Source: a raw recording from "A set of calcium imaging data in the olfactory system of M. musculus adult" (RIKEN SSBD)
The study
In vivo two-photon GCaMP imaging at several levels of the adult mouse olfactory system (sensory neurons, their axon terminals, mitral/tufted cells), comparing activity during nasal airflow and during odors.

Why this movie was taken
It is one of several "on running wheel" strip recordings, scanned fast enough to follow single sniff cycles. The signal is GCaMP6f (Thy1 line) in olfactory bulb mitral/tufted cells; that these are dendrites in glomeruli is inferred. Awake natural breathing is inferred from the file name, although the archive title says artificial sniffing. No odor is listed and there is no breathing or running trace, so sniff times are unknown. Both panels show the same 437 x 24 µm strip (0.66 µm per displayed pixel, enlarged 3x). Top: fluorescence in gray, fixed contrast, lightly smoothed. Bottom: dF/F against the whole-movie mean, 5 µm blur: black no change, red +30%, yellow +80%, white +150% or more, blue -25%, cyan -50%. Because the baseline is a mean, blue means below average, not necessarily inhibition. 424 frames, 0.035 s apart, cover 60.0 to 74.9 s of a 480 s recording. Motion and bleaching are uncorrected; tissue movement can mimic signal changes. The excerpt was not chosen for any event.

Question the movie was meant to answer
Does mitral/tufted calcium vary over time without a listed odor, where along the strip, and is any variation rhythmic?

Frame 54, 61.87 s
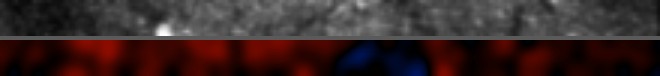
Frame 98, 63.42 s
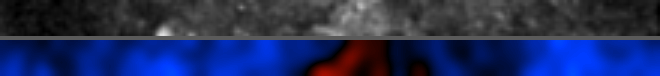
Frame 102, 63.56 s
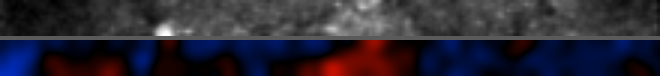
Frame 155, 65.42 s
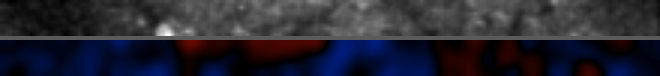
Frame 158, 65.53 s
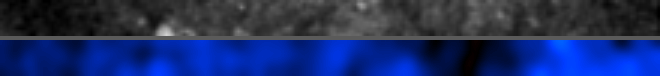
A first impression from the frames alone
One glomerulus-sized patch fires irregular, non-rhythmic bursts on its own. Seen: about 65 µm of dendrites rises repeatedly (60.42, 62.89, 66.13, 67.08, 68.59, 70.14, 72.47 s; about 15 to 37% above mean), with sharp edges, often while neighbours are average or low. It is also the territory that lacks the 5.7 Hz peak. No odor is listed. Inference: it may follow something other than each breath, such as ambient or self odor, occasional strong sniffs, spontaneous receptor activity, top-down input, or intrinsic bursting of external tufted cells synchronised within one glomerulus. Independence from neighbours makes movement a poor cause.

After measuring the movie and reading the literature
One smell-map patch flares independently of its neighbours
In one 15-second recording from an awake mouse with no listed odor, a single sharply bounded patch about 60 µm wide in the olfactory bulb brightened briefly at seven of seven reported moments, in five of them while all four measured neighbouring regions stayed below +10%; the cause is unknown.

What cannot be tested comes first. No breathing, running, odor or axon-terminal record exists here, so no cause can be tested, and axial motion cannot be measured. Motion terms also explain 31% of the patch's variance, above a null of 16%.

Glomeruli each collect input from one receptor type, so neighbours can behave as separate channels. The first reader saw one patch flaring alone. The pixels show it at 7 of 7 stated times, up 22 to 54% on my scale with noise near 1%, and up 16 to 36% after motion is regressed out. Signal within the block is uniform, and correlation falls below zero by about 16 µm outside one edge and 8 µm outside the other. None of four neighbouring territories correlates with it significantly, while the same test detects strong correlation among neighbours. The frames show the same block, sometimes with a dim surround.

The claim must be kept narrow. All four neighbours are below +10% at 5 of the 7 chosen bursts, but at only 6 of 13 found by threshold, near the base rate of 39% of frames. Strictly solo peaks are 4 of 10, no more than in some ordinary patches. So the distinctive feature is lack of correlation, not solitary firing. Irregularity is unremarkable: 15 s cannot separate random from slowly rhythmic bursts.

The patch lacks the neighbours' 5.7 Hz power peak. Its raw coherence at that frequency (0.41) falls to chance level with one neighbour and remains slight with another after motion regression, so whether it carries any breath signal is unresolved. Firing when the rest of the bulb is quiet, suggested by the kymograph, is not significant once lags are corrected.

Could processing create it? Averaging over 15 s sets only the zero level, and 5 µm blur cannot make a 64 µm block; I also measured from the gray panel. Gamma inversion affects amplitude. The excerpt is 15 of 480 s, so how typical it is remains unknown. A block-limited focus change is unlikely but open.

A similar patch appears in 1 of 3 other movies; in all, 2 of 15 territories are nearly uncorrelated with the rest. The best reading, inferred, is one glomerulus following its own sensory channel; intrinsic bursting and top-down input remain. Odor-free transients in single glomeruli are already published (PMC8059884), awake irregularity can reflect sniffing, and the probable source study, seen only through a citation, reports glomerulus-specific oscillation. This is another example of known heterogeneity.

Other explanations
1. Intrinsic external tufted-cell or local circuit bursting in one glomerulus: about 20%. For: synchrony, widths about 0.1-0.2 s, no phase locking. Against: nothing direct; untestable without input imaging.
2. Top-down or state modulation, or lateral inhibition (S up while others are down): about 15%. For: Rt below -15% at 4 of 7 bursts. Against: cross-correlation minimum p=0.32; burst-triggered dips p=0.24 and 0.34 after lag correction.
3. Focus or movement artefact: about 10%. For: motion terms explain 31% of S (null 16%) and similarity in S rises with brightness. Against: 7 of 7 bursts survive regression; similarity elsewhere is unrelated to S (p 0.67-0.93); lateral shifts are sub-pixel; a focus shift would have to affect one block.
4. Unresolved or mixed cause: about 10%. This includes bursts tracking single strong sniffs, which is not testable here.
5. The reverse concern: some of the neighbours' shared fluctuation is motion (47% of Rt, 31% of WL; Rt follows the bright blob at r 0.71), so part of the contrast with S may be movement in the neighbours. After regression S-Rt is r 0.12, S-WL 0.06, S-M -0.01, so S remains uncorrelated.

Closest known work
Nearest opened: PMC8059884 (passages). Its Figure 6F caption describes spontaneous transients in one glomerulus without odor, in glutamate and mitral/tufted calcium, mostly but not always matching. Same: odor-free transients in mitral/tufted tufts of one glomerulus. Different: red indicator; the passages read do not test independence from neighbours or breathing. Left as new: only this example, a neighbour-uncorrelated patch in 1 movie here and 1 of 3 others.
PMC3610170 (passages): awake mitral/tufted calcium looks irregular but is well predicted by sniff timing. Different: odor responses; it warns that irregularity may be sniffing.
PMC12506969 (passages): cites glomerulus-specific sniff-driven oscillation without odor. Different: interneuron imaging and airflow behaviour.
PMC5179112 (passages): respiration-driven bursts in mitral/tufted cells, reduced by stimulating some glomeruli. Different: single-unit spikes.
PMC8127944 (passages): awake Thy1-GCaMP6f glomeruli in odor plumes; no matching odor-free result in the passages read.
PMC6596515: not in the open collection, not read.

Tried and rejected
- Slow periodicity of about 1.4-1.5 s: rejected against AR(1) (p=0.42).
- S firing in antiphase to, or before, population troughs: pointwise significant (Rt at +0.42 s) but not after lag correction (p 0.24-0.34).
- Bursts tied to inferred breath rate: none (p 0.4-0.95), weak proxy.
- Phase locking to the 5.7 Hz rhythm: none.
- A breath-linked component in S: raw coherence looked real but fell to 0.17 (Rt, null 0.16), 0.24 (WL, null 0.16) and 0.09 (M, null 0.20) after motion regression; no longer claimed. The bright blob itself has coherence 0.69 with Rt, which fits shared motion at that frequency.
- Cross-validated lag prediction as proof of independence: weak. Scores are negative for S (-0.36) and also for the far-left patches (-0.31, -0.21).
- Lateral motion as the cause of bursts: rejected with an injected-shift control and regression.
- Lag and amplitude values in a check for L, WL, M, Rt and S were invalid (division by a near-zero mean) and redone in a check. A check failed on syntax and was rerun as a check.

